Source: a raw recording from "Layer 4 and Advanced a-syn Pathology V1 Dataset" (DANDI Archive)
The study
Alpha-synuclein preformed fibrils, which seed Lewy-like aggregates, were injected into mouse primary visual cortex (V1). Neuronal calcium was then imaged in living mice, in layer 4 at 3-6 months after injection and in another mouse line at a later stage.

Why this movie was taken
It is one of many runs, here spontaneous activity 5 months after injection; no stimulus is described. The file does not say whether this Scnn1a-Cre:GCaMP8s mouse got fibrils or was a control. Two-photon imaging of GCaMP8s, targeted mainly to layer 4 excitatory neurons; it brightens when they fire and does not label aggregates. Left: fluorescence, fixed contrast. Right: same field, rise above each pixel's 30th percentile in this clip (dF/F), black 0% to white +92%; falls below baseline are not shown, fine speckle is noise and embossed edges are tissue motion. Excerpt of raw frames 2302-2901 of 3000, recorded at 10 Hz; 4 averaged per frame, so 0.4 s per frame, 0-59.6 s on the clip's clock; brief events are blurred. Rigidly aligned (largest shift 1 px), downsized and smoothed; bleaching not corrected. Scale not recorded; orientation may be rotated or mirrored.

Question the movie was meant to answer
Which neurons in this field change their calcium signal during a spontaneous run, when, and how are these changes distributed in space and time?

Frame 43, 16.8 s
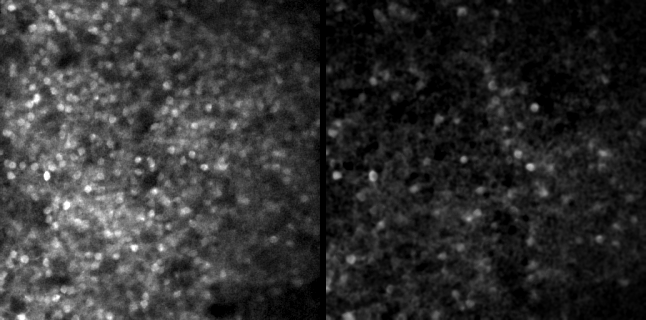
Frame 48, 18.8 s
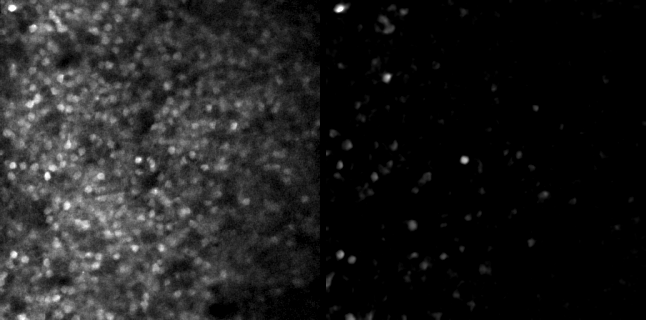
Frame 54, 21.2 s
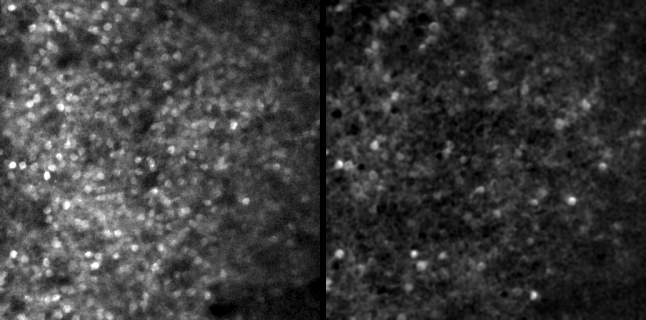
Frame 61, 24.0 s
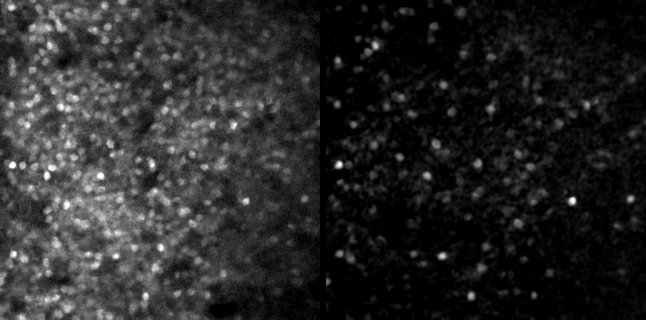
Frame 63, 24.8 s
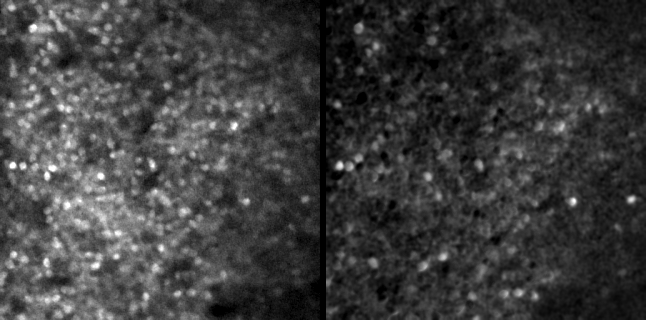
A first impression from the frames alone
A fixed three-cell chain is re-recruited several times across 40 s. Somata at the same three positions are raised together, with varying strength, at 49.2-50.8 s and 57.6-58.8 s. Two of the three are visible at 52.4, 54.4 and 59.6 s, and weaker members appear at 16.8 and 20.4 s. The global background is very different at these times: rising patchy haze at 16.8 s, near-trough at 52.4 s and motion at 58.8 s. One shared brightness change is therefore a poor explanation. The notes describe local co-activation as passing events, but this looks like a recurring microgroup. Inference: shared thalamic input or mutual excitation. Known from other work: nearby layer 4 excitatory neurons are recurrently connected.

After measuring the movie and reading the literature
Three neighbouring brain cells join a scattered group
In one minute of one mouse recording, three neighbouring visual-cortex cells really do brighten together several times, but they follow cells scattered across the view, and distant trios chosen by the same test behave just like them.

The first reader saw three neighbouring somata light up together repeatedly over 40 s and proposed a local microgroup with shared thalamic input or mutual excitation. The sighting holds. The special local bond is not supported, and its cause cannot be tested: there is no second run of this mouse, no behaviour record and no perturbation.

The reader gave no coordinates. The chain that fits is three separate cell bodies near x 165-170, y 86-111. After neuropil subtraction all three are raised at 4 of the 9 listed times, two at 4 and one at 1. Pair correlations are about 0.55-0.65, survive full neuropil subtraction and removal of global signal and motion, and are as clear before the reader's main events. Leakage is a poor account, since correlation drops between the cells and nearby D and F do not join.

The chain's nine closest partners lie 92-165 px away. In both splits of the clip, cells more than 60 px away chosen in one half tracked the chain in the other at r = 0.83 and 0.79, and removing them took most coupling away. What remained was ordinary: 49% of 80 distant triplets selected by the same two-half test kept as much or more. The chain was also picked by eye. It is the only one of 1,072 compact chains strongly correlated in both halves, where chance predicts 0.6.

Several measurements point the other way. At weak thresholds compact chains are about twice as common as chance (24 against 10 at r >= 0.2, p = 0.007). Active chains are enriched in this movie and in 1 of 5 others, borderline in 1 and absent in 3. Correlation falls slightly with distance, and B and C keep 0.61 in one half. So weak local clustering probably exists on average here; this chain does not show more than that.

Processing does not explain it: traces came from the re-registered fluorescence panel, and rises last seconds. Averaging to 0.4 s does hide firing order, and one minute gives few independent events.

Recurring spontaneous ensembles in mouse visual cortex are known (PMC8376248), as is weak local similarity of tuning (PMC4974656). In barrel cortex layer 4, correlated ongoing input was traced to cortical coupling rather than thalamus (PMC5027246). The record links no paper and describes no such analysis. Little is left as new: one example in one layer 4-targeted recording, injection status unknown.

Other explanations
1. A true local microgroup with mutual excitation or private shared input (about 15%). For: all the 'against' measurements above. Against: its residual coupling is ordinary for far triplets (49% match it); 1 observed vs .6 expected; neighbours D and F do not join. A single triplet gives little power to exclude it.
2. Shared focus or motion change (6%). For: similarity to the mean image correlates .23-.31 with A/B/C; component 3 correlates -.54 with the sharpness proxy. Against: sharpness correlates -.03 to -.07 with A/B/C; shifts regressed; neighbour F behaves oppositely.
3. Neuropil or leakage (2%). For: haze rises at some events; one of five empty spots is +.12 to +.27. Against: r survives full subtraction and amplitude order changes between events.
4. Processing. Averaging 4 frames (0.4 s) hides firing order and can make near-coincident events look simultaneous; it cannot place the shared seconds-long rises in three separate somata. Rigid alignment, smoothing and the per-pixel baseline are unlikely: I re-registered and measured the fluorescence panel. A single plane cannot show partners above or below. The one-minute excerpt limits independent events and can raise slow correlations; r stays .48/.45/.57 after high-pass.
5. Fibril effect: untestable, injection status not recorded.

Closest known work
Nearest: PMC8376248 (opened), 2021: recurring ensembles of co-active neurons in spontaneous activity of awake mouse visual cortex, with pairs tested by circular shift. Same: recurring spontaneous co-activation. Differs: layer 2/3, GCaMP6, tracked for weeks. Left as new: only one example in a layer 4-targeted GCaMP8s recording.
PMC4974656 (opened), 2016: weak clustering of tuning in mouse V1, length constant about 38 um. Compatible with the mild compact enrichment here. Differs: visual tuning, not spontaneous timing.
PMC5027246 (opened), 2016: correlated ongoing input to nearby layer 4 cells (mean about .5) arises mainly from cortical coupling, not thalamus. Differs: barrel cortex, patch recording; it bears on the thalamic idea only by analogy.
PMC8643497 (opened), 2021: fibril-seeded mice had higher pairwise correlation during whisking, not when stationary. Differs: layer 2/3 somatosensory cortex, striatal injection.
PMC5519560 (not opened, search abstract only): neuropil activity coherent across the surface of V1.

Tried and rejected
Leakage, by line profiles and empty spots. Neuropil at 0, 0.7, 1.0. Motion and focus. Dependence on the reader's frames. Slow trend alone: high-pass .48/.45/.57, smoothed derivative .38/.42/.60. Cross-validated regression on five population components gave negative R2 in most cells, with residuals from -.54 to .62; judged overfitted and replaced by the held-out ensemble, time-shift control and matched far triplets. Selection: .3% of all chains and 1% of active chains reach the triplet's minimum r (global signal removed), so circular-shift significance does not suffice after choosing by eye. Split-half transfer of chains selected in one half is poor in general: 1 of 13 and 1 of 16.

